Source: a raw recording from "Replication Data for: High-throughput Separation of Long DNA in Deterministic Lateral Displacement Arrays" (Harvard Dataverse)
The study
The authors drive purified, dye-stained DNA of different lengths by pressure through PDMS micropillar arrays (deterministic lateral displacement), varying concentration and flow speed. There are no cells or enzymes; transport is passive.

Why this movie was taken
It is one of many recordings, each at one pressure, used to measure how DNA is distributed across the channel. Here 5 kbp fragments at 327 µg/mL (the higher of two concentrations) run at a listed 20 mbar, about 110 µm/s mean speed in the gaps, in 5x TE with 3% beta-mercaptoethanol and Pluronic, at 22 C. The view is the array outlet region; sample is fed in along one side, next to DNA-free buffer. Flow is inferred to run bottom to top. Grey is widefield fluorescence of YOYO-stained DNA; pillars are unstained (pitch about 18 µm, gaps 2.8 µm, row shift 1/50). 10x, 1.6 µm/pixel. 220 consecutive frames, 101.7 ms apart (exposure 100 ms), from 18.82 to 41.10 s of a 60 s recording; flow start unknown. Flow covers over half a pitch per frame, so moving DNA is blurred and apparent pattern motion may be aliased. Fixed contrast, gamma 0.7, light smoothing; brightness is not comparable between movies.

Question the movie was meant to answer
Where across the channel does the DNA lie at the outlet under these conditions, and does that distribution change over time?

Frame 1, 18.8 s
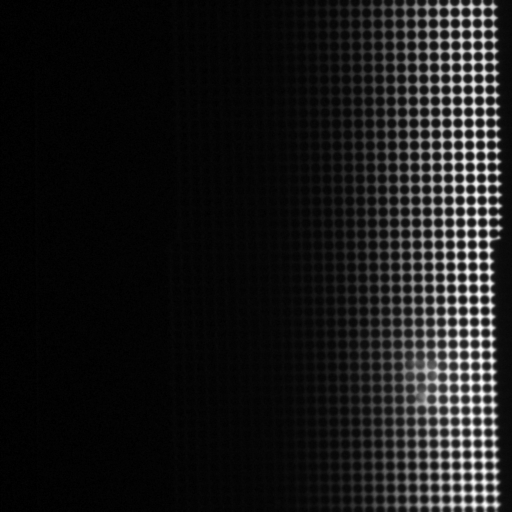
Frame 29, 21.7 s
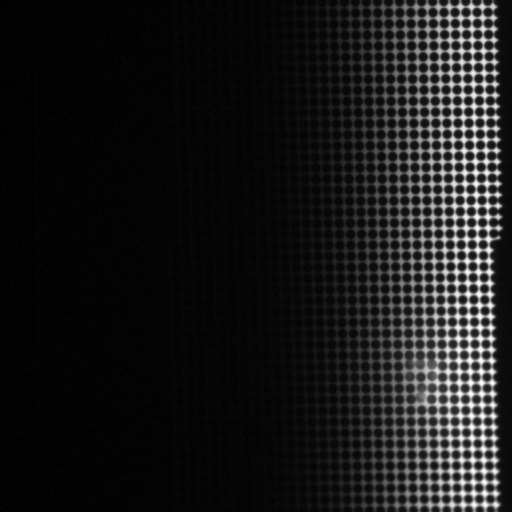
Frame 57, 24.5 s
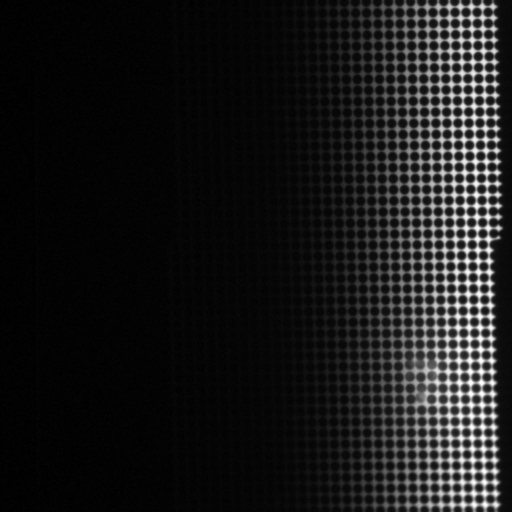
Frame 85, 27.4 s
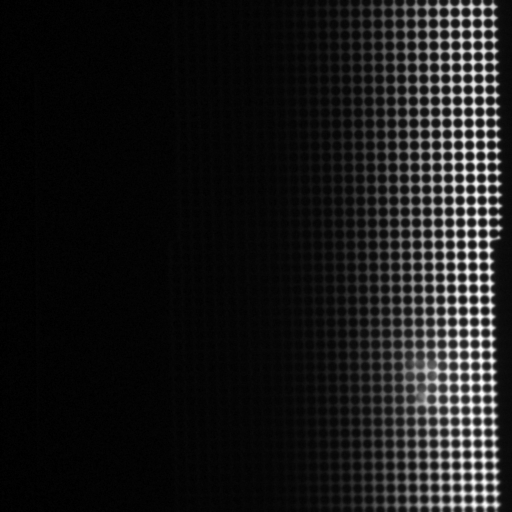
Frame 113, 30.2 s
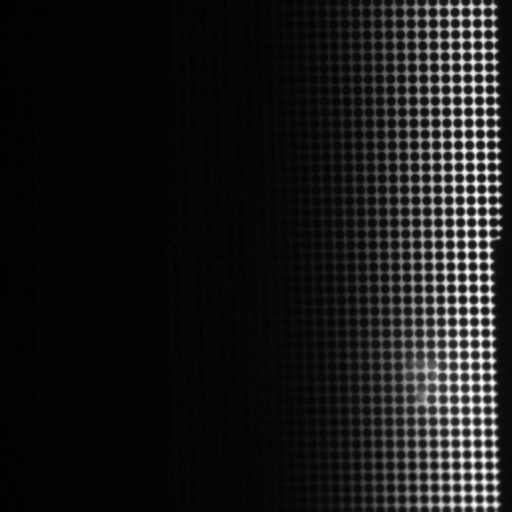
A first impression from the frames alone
DNA-rich lanes move at about half the speed of the dilute flank, so the array may act as its own viscometer. Faint brightness fluctuations travel downstream at about 45–50 µm/s in the dense lanes and 100–110 µm/s in the flank throughout the recording (measurements in the notes; they cannot be read from the stills). All lanes should share nearly the same pressure drop, and the wall should slow only the nearest lane or two. A twofold slowing then implies roughly doubled viscosity. As established knowledge, polymer solutions near overlap have a viscosity about twice that of the solvent, which fits the notes' guess that these coils are near overlap. It is inference that viscosity causes the slowing. If it does, coils in different lanes experience different flow speeds, residence times and perhaps bumping thresholds within one recording.

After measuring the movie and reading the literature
DNA-rich lanes flow slower, probably from raised viscosity
In one recording of concentrated DNA in a pillar array, brightness patterns in the DNA-rich lanes drift at roughly two thirds of the speed of the dilute lanes beside them, while the one usable recording with tenfold less DNA, at a higher pressure, shows only a 1-9% fall; thicker liquid is the likely but untested cause.

What is missing comes first. There are no tracer beads, no rheology of this sample, no dilute movie at the same pressure, and only one high-concentration recording slow enough to measure. The cause is therefore inferred.

Lanes between pillars share one pressure gradient, so they should run at nearly the same speed unless some hold thicker liquid or narrower gaps. The first reader reported that DNA-rich lanes move at half the speed of the dilute flank. I followed faint brightness fluctuations lane by lane. All 20 lanes measured drift downstream. Speed is about 85-92 um/s in the dilute flank and declines over some thirteen lanes to about 50-60 um/s beside the DNA-rich wall. The ratio is 0.64 (0.61-0.68), similar in both halves of the recording and in top and end fields. The slowing is real but smaller than claimed. Its size also depends on the estimator: in matched lanes the ratio is 0.72-0.75 with the standard wavelengths, 0.76-0.81 with longer ones and 0.69-1.00 with the longest, noisiest ones. Shuffled frames show no drift, and injected signals show no bias that would create the contrast.

The strongest evidence for an effect of DNA is the tenfold more dilute movie, where matched lanes near the same wall differ by only about 1-9%. It ran at 100 rather than 20 mbar, so pressure is a remaining confounder. The paper gives C/C* of 0.64 and 0.083, for which a published DNA curve predicts feed viscosities of about 1.8 and 1.09 times solvent. The main movie implies 1.55-1.70 in the brightest lanes, plausible if the stream is diluted at the outlet.

Other results count against a clean viscosity reading. A smooth curve in position alone fits the main movie as well as the law in DNA signal, so concentration and position cannot be separated within it. Lower-field lanes are slower than equally bright upper ones, near a stuck object, and the dilute movie slows locally there too. Fouling on the sample side thus remains a serious rival. I put viscosity at about 70%. Changed bumping thresholds have no support, since this DNA is not displaced at either concentration.

The paper, as far as read, quotes one mean speed per pressure and reports no lane speeds. Shared-pressure viscometers and pore-scale viscosity maps exist, and the same group mentions higher local viscosity in DNA waves. What is left is modest: in one movie, a sample below overlap appears to slow its own lanes, readable without beads.

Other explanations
(1) Fouling or narrowing on the sample side that grew between runs: ~14%. For: a stuck object coincides with slower lanes in both movies; position-only curves fit as well. Against: the object is in all five movies, and the top field, away from it, has the full gradient.
(2) Velocity bias (short-wave structure, noise, different streamlines or depths in dense and dilute lanes): ~9%. For: the ratio moves toward 1 with long wavelengths. Against: shuffles and injections; gamma-encoded data give the same ratio; the control is near-flat although its lanes also differ widely in brightness.
(3) A lateral profile that depends on pressure, not DNA: ~4%. Not separable, because the control ran at 100 mbar.
(4) Fixed wall or array geometry: ~3%. Against: the control is nearly flat up to its last lanes (0.93-1.03 in whole-height settings). The last lane may carry a wall effect.

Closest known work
Nearest in principle: PMC12943604 (opened, passages), two streams sharing a pressure drop, viscosity read from channel occupancy. Same principle; different fluids and readout.
Nearest in system: PMC10603618 (opened, passages), same laboratory, DNA in pillar arrays; says waves influence flow 'by their higher local viscosity' and calls for velocimetry. Differs: semidilute elastic waves, no lane-speed map met.
PMC7366636 (opened, passages): local viscosity mapped in a pore network by velocimetry plus rheology. Differs: one xanthan phase, viscosity varying by shear, added tracers.
PMC10893274 (opened, passages): DNA waves in arrays at C/C* ~4; no lane speeds met.
PMC6432494 (opened, passages): DNA specific viscosity against C[eta]; supplies the expected size.
PMC9611613 (source, opened): same movies; no lane velocities in what was read.
PMC5517621 (abstract only): co-flowing glycerol and water.
Left as new: a lane-by-lane speed contrast read from the DNA's own fluctuations, in a sample below overlap, in one movie.

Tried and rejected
Peak of the raw cross-correlation: noisy and probably affected by pillar periodicity, replaced by low-wavenumber phase. Fit by local DNA signal as proof of viscosity: withdrawn, since position-only curves do as well. My first fits left out the last lane; all 20 lanes are now used. Could processing or excerpting produce the contrast? Gamma-encoded and linearised data agree (0.71-0.77 and 0.72-0.75); both time halves agree; averaging over a lane and over depth means only a fluctuation-weighted speed is measured, and wavelength choice changes its size. Only the middle 22 s of the recording was seen. Velocities at 500-2000 mbar: weak or erratic peaks unrelated to nominal speed, so shear thinning was untestable. Absolute speeds against u = Q/A: not used, because the low-concentration estimates change with lag.

